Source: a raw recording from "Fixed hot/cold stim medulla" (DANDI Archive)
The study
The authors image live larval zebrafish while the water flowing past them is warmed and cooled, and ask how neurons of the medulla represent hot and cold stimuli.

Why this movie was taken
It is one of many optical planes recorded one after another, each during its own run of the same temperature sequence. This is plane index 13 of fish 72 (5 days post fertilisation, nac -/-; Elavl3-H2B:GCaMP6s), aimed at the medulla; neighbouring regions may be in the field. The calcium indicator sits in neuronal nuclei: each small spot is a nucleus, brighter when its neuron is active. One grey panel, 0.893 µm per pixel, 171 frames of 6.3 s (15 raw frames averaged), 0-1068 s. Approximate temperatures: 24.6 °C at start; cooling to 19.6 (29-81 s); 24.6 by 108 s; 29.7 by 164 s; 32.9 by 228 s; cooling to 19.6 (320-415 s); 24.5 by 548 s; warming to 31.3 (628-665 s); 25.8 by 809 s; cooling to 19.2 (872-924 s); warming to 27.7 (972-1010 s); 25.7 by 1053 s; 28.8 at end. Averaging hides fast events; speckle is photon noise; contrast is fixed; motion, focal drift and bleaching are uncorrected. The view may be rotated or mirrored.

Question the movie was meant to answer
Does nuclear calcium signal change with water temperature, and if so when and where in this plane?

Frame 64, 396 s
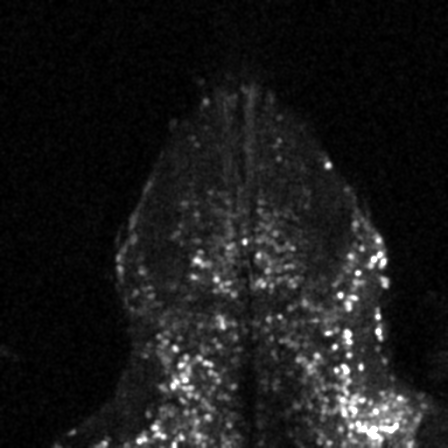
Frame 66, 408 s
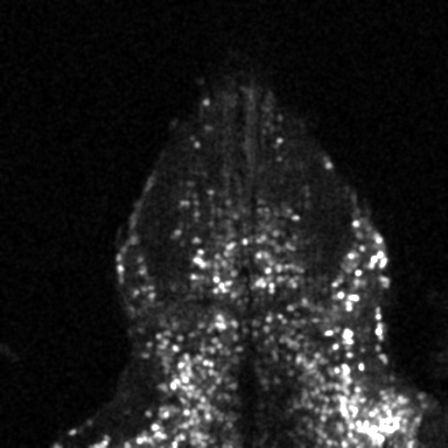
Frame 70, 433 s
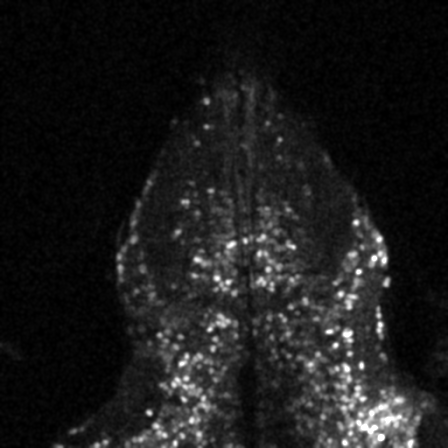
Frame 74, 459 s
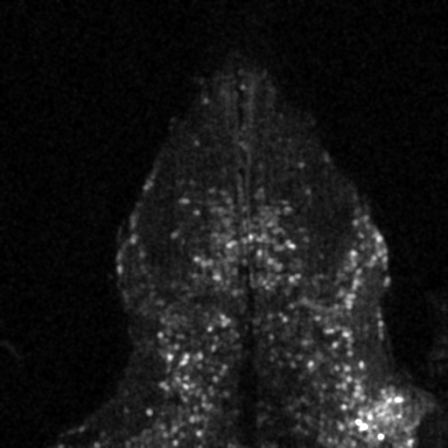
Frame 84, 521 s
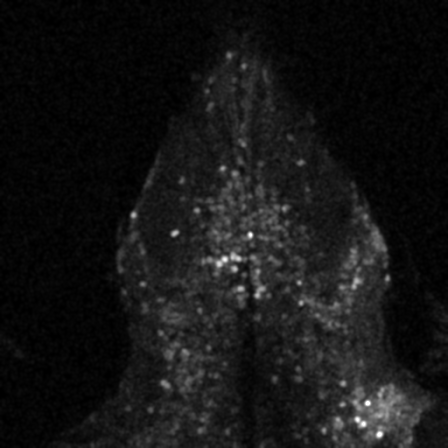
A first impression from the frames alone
The cold response splits into a large transient and a smaller plateau, and slight warming removes both while the water is still cold. In the frames, the signal peaks at 415 s as the fall ends, decays through 433-459 s in steady cold, holds a plateau to about 496 s, and is mostly gone by 515-521 s at only about 20.5-21 °C. The same neurons were strongly active near that temperature while cooling (402-408 s). The pattern repeats at 930-986 s. Inference: an adapting cooling-rate drive, a weaker cold-level drive, and active inhibition by warming that overrides cold level. Loss of cold drive alone or a direct effect of temperature on the indicator would not give this history dependence.

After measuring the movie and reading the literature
Cold-responsive neurons adapt, then fall quiet on slight warming
Many fish hindbrain neurons that brighten as water cools partly adapt while it stays cold and dim within about 25 seconds of gentle rewarming, although the water is still cold, a pattern long known in cold receptors of other animals whose cause was not tested here.

Neurons of the hindbrain that respond to cold could report how cold it is, how fast it cools, or both. The first reader saw a peak, a plateau and an early loss on slight warming, and inferred two cold drives plus an inhibitory override.

What cannot be settled comes first. No inhibition was blocked and no input recorded, so the cause is untested. The models work on population averages from two fish.

The pattern is real. In the main movie 193 of 225 cells with a clear plateau in both long cold episodes fall below half of it both times as the water warms to about 21-22 °C; over the five usable movies the count is 874 of 1278. The mean falls from 1.12 at 496 s to 0.37 at 515 s with water near 20.5 °C, where the same cells gave 3.85 while cooling. Drift is a small part: nuclei that ignore cold dim 10-16%, four depths agree, and a signal tolerant to sideways shift still falls to 0.35. Fish 95 is weaker: its second-episode fall is close to what cold level alone predicts, only 123 of 250 cells fall both times, and in its short first episode most cells were brighter on warming. Fish 92 lost its signal.

The peak and plateau are unevenly shared: plateau-to-peak ratio runs from 0.09 to 0.99, and each cell keeps its ratio in the next episode (Spearman 0.72).

For the cause, each model was asked to predict a temperature episode it had not seen. Cold level alone failed on the long episode. Subtractive adaptation alone was better but not enough. Adaptation plus a boost from cooling rate did best overall (mean error 0.072), and adding suppression by warming made it worse in 4 of 5 movies. So the reader's cooling-rate drive is supported, while the override is not required. It is not excluded: cooling-rate gain with warming suppression and no adaptation scored 0.076, won in one movie, and beat adaptation alone in all five. In simpler tests results also went against adaptation: level-only did better on the main movie's third episode and in 6 of 15 groups with rewarming hidden. A few nuclei rise at warming in both episodes, but steady-temperature rises also recur, so they are no evidence for an inhibitory source.

Peak, adaptation and silence on warming are classical for cold receptors; channel desensitisation reproduces them, with hysteresis, in mammalian endings (PMC4591370). Hindbrain cells could inherit it. What is left as new is the case itself, in fish hindbrain, with a stable spread between cells. No paper for this dataset was found, so its authors may already plot it.

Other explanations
1) Reader's version: cooling-rate and cold-level drives with active inhibition by warming. For: MW predicts nearly as well as AM (0.076 vs 0.072) and beats adaptation alone in 5/5; tonic cells of fish 72 fall 0.05-0.15 of peak further than masked adaptation fits predict. Against: the warming term stops helping once adaptation and cooling-rate gain are both present (better in 1 of 5); fish 95 tonic cells err the other way (-0.18). No source of inhibition shown: nuclei rising by >0.5 at warming onset in both episodes were 0 of 582 in the main movie, 3, 0 and 6 in the other fish 72 planes, 17 of 638 in fish 95. At >0.3 they recur more than chance (7 vs 0.9 expected in main), but rises at steady temperature recur too (12 in main), so this is not specific. About 25%.
2) Cold-level drive plus indicator decay only. Worst on the second episode in all five movies and overshoots there by 0.15-0.22. Indicator persistence would act the opposite way. In fish 95 the mean fall is close to this. About 5%.
3) Focus or position change. Control nuclei lose 10-16%; four depths agree; shift-tolerant signal still falls. Contributes a little; about 3%.
4) Thermal or logging lag. Fish lagging the water would enlarge the hysteresis; fitted lags were allowed and did not rescue level-only. About 2%.

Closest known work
Nearest: PMC4591370 (opened). Mammalian cold nerve endings fire transiently on cooling, settle to a static rate and go silent when temperature rises; a TRPM8 model with desensitisation gives peak, plateau, silence and hysteresis without inhibition. Left as new: seeing the pattern in fish hindbrain nuclei over minutes-long ramps, with a stable spread of plateau/peak ratio between cells.
PMC9358291 (opened): fly larval cold neurons, peak set by cooling rate, steady rate set by temperature, usually abrupt stop on fast return; they continued for some time on slow return, unlike most cells here. Noxious cold, peripheral.
PMC8374708 (opened): mouse lamina I projection neurons encode cold end temperature and accommodate in held cold. Closest second-order vertebrate case; the passages read do not describe silencing by slight warming.
PMC7272120 (opened): warming suppresses ongoing cool-driven firing of mouse C-fibres; peripheral.
PMC10624821 (opened): fly thermosensory projection neurons range from non-adapting to ON-only.
PMC4843090 (opened): insect cold receptors excited by cooling and inhibited by warming.
No zebrafish report found.

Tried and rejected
Not run, not available: receptor block, step-warming holds, raw 2.4 Hz frames, 3D motion correction. Temperature was rebuilt by linear interpolation of the listed events, so values between them are approximate.
Could processing make it? 6.3 s averaging blurs onset by a frame but cannot give opposite signals at one temperature. The single plane allows focus loss: checked with control nuclei, four depths and a 3-px tolerant signal, and it explains only a small part. The fixed display clips about 7% of cold cells at the peak, which lowers the peak and weakens the effect. Indicator nonlinearity could steepen the fall but not create direction dependence. Averaging over cells hides variety, so cell counts are given. Bleaching is rejected (signal recovers at 905-930 s).
A correction to my first reading: I had put subtractive adaptation alone at 80%. Leave-one-episode-out tests show it is not enough: a cooling-rate gain is also needed, and the warming-suppression rival is close. The cluster brightening in frames 82-84 did not repeat as a group: the 30 rising nuclei had mean change -0.22 in the third episode.

